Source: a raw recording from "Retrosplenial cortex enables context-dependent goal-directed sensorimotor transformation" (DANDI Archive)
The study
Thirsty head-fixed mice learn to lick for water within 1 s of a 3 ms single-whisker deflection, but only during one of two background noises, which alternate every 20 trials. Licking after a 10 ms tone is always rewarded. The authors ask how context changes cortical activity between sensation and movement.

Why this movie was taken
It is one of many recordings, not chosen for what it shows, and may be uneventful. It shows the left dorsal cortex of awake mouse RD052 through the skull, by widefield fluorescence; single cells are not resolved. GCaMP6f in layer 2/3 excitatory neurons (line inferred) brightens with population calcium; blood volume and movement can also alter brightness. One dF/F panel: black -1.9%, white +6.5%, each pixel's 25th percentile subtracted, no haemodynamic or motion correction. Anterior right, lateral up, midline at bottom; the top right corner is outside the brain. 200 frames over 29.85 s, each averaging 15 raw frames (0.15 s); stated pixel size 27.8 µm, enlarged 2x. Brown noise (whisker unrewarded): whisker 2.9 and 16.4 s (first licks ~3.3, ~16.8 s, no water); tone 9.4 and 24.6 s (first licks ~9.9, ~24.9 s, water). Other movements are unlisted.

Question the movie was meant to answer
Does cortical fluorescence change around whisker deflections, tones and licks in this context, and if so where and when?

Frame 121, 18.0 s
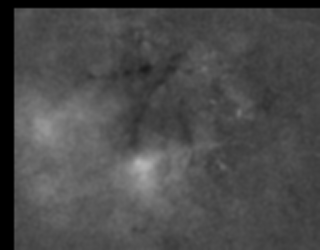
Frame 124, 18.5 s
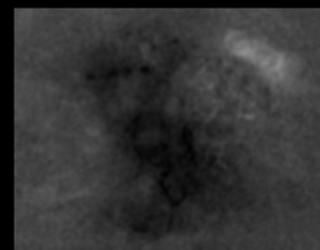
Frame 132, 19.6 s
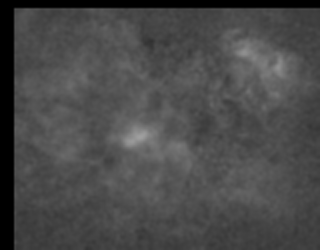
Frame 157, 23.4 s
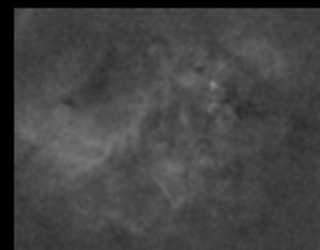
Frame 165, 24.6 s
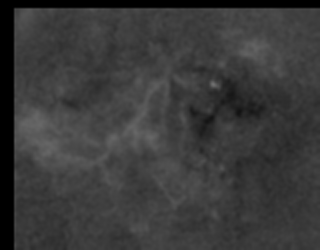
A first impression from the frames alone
Curved burst wraps around a quieter core with no listed cue. Seen: at 20.4 s a strong C-shaped band with a sharp outer edge appears, concave toward the posterolateral side, where cortex stays dim; no vessel relief or black edge patches accompany it, and the notes report onset within one frame. A round patch would be expected if one area fired evenly. Inference: a belt of fields may fire while the enclosed field does not, a wave may be caught along its front, or the band may follow the border between auditory and secondary somatosensory cortex. An unlisted sound or movement could be the trigger.

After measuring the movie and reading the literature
Uncued C-shaped burst in mouse hearing cortex
With no listed cue, a brief burst lit a C-shaped strip of one mouse's hearing cortex; its shape resembled one of that mouse's three tone responses, as other uncued bursts there also do, and the dim patch inside the C may simply be poorly imaged.

The tests that would settle this cannot be run here: raw 100 Hz frames for a front, sound and face-video records for a trigger, baseline brightness for the core, and tones of several frequencies for the map. One test that could be run went partly against my first reading.

What is seen is one event. At frame 137 (20.4 s) the auditory region of mouse RD052 brightened in a C or J shape of about 0.6 mm2, peaking 2.3% above neighbouring frames. The one-frame jump, 1.16%, is over twice the next quiet jump. There is no vessel relief, the box outside the brain is steady, and the single GFP clip shows no auditory rise over threshold. Calcium is the likely source. The region was already mildly raised half a second earlier. It is the largest of about five uncued auditory rises in this clip.

Is it a replay of the tone map? The C correlates 0.61 with the 9.4 s tone, 0.37 with the 24.6 s tone and at most 0.19 with the weak tone response of the second session: one tone of three. Its peaks lie close to those of the first tone (3.9 px, 12.2 by chance, p=0.002) but not the second (p=0.16). Uncued auditory rises in general correlate 0.50 with that tone (median), so the C is not special in this respect. The RD039 L-shape correlates only 0.24 with it, so 'repeats' means loosely similar, in one of five other movies. What survives is broader and more ordinary: uncued auditory rises occur in four of five GCaMP movies, with median tone correlations of 0.37 to 0.62, and in none of one GFP movie. Field names are inferred from position.

The quieter core is weak evidence for a silent field. It barely fluctuates (SD 0.19% against 0.63%) and is covered by a dark edge patch during licks. It may be poorly imaged, although RD039 has no such patch and still shows an L.

Processing could have shaped part of this. Averaging 15 raw frames could turn a fast front into a still C, and dF/F near a dim window edge could hollow a filled patch. Percentile subtraction and smoothing would not create a one-frame rise.

The cause is untested. A stray sound, a twitch or vocalisation, or spontaneous activity all remain open; auditory neurons are known to change at spontaneous whisking. The nearest opened paper, PMC11875052, shows multi-area tone responses in widefield; only the absence of a listed cue is left as new. The source paper, in the passages read, reports tone-evoked A1 activity but no such uncued events.

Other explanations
1) Core poorly imaged, so the C is a filled patch cut by the edge of the optical window: about 40% as a contributor. FOR: core quiet SD 0.19 against 0.63; core follows the band with slope 0.23, r 0.82; 0 of 5 independent components peak in it in this movie; the dark edge patch covers it at f80 (100% of samples). AGAINST: RD039 has no dark patch there yet shows an L; the noise map could not measure baseline brightness. 2) Active belt round a truly silent field: about 15%; an inactive field cannot be told from an unseen one. 3) Travelling wave: about 10%; 5 of 5 sites share one frame, but 15-frame averaging would blur a front crossing about 1 mm in under 0.15 s into a static C, so fast waves are untested. 4) Band along the auditory/S2 border: about 10%; peaks match one tone, not whisker frames. 5) Blood, motion or illumination: about 3%; one-frame rise, no vessel relief, steady outside-brain box, one GFP clip negative. 6) Epileptiform GCaMP event: about 3%; PMC5604087 describes widefield events over 10%, this is about 2% and local.

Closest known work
Nearest: PMC11875052 (opened): widefield GCaMP of mouse auditory cortex, where low tones activate three areas (A1, A2, AAF) and higher tones 'complex spatial patterns'. Same: several spots in the auditory region together; differs: sound-evoked. What is left as new is only that such a multi-spot pattern appears without a listed cue in awake task mice. PMC12630032 (opened): GCaMP6f widefield tonotopy in AAF, A1, VAF, A2; evoked. PMC3714279 (opened): belt fields UF and DP respond to slow FM reversal; evoked, flavoprotein. PMC13326863 (opened): auditory neurons modulated at spontaneous whisking/twitches; a candidate trigger, two-photon cells, not a map-shaped event. PMC5604087 (opened): epileptiform widefield events, larger and recurrent. PMC12866753 (abstract only): spontaneous and sound-evoked auditory activity occupy distinct subspaces in wake, which speaks against simple replay.

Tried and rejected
My first claim that the C specifically matches the tone map: weakened by the auditory-rise comparison, the second tone and the second session. RD039 as the same shape: direct correlation 0.24, and f137 against RD039's tone 0.13; its match to its own tone (0.57) is at its own auditory-rise median (0.55), so not special. High-frequency noise as a baseline-brightness proxy: flat, uninformative. Convex-hull cavity mask: too shallow, blurred by the band. Dark edge patch as sole cause: absent in RD039. Independent components: none centred in the core in the main movie. Circle fit: radius 25 px, of little use. Not runnable: raw 100 Hz frames, sound and video records, baseline fluorescence, tone maps at other frequencies.

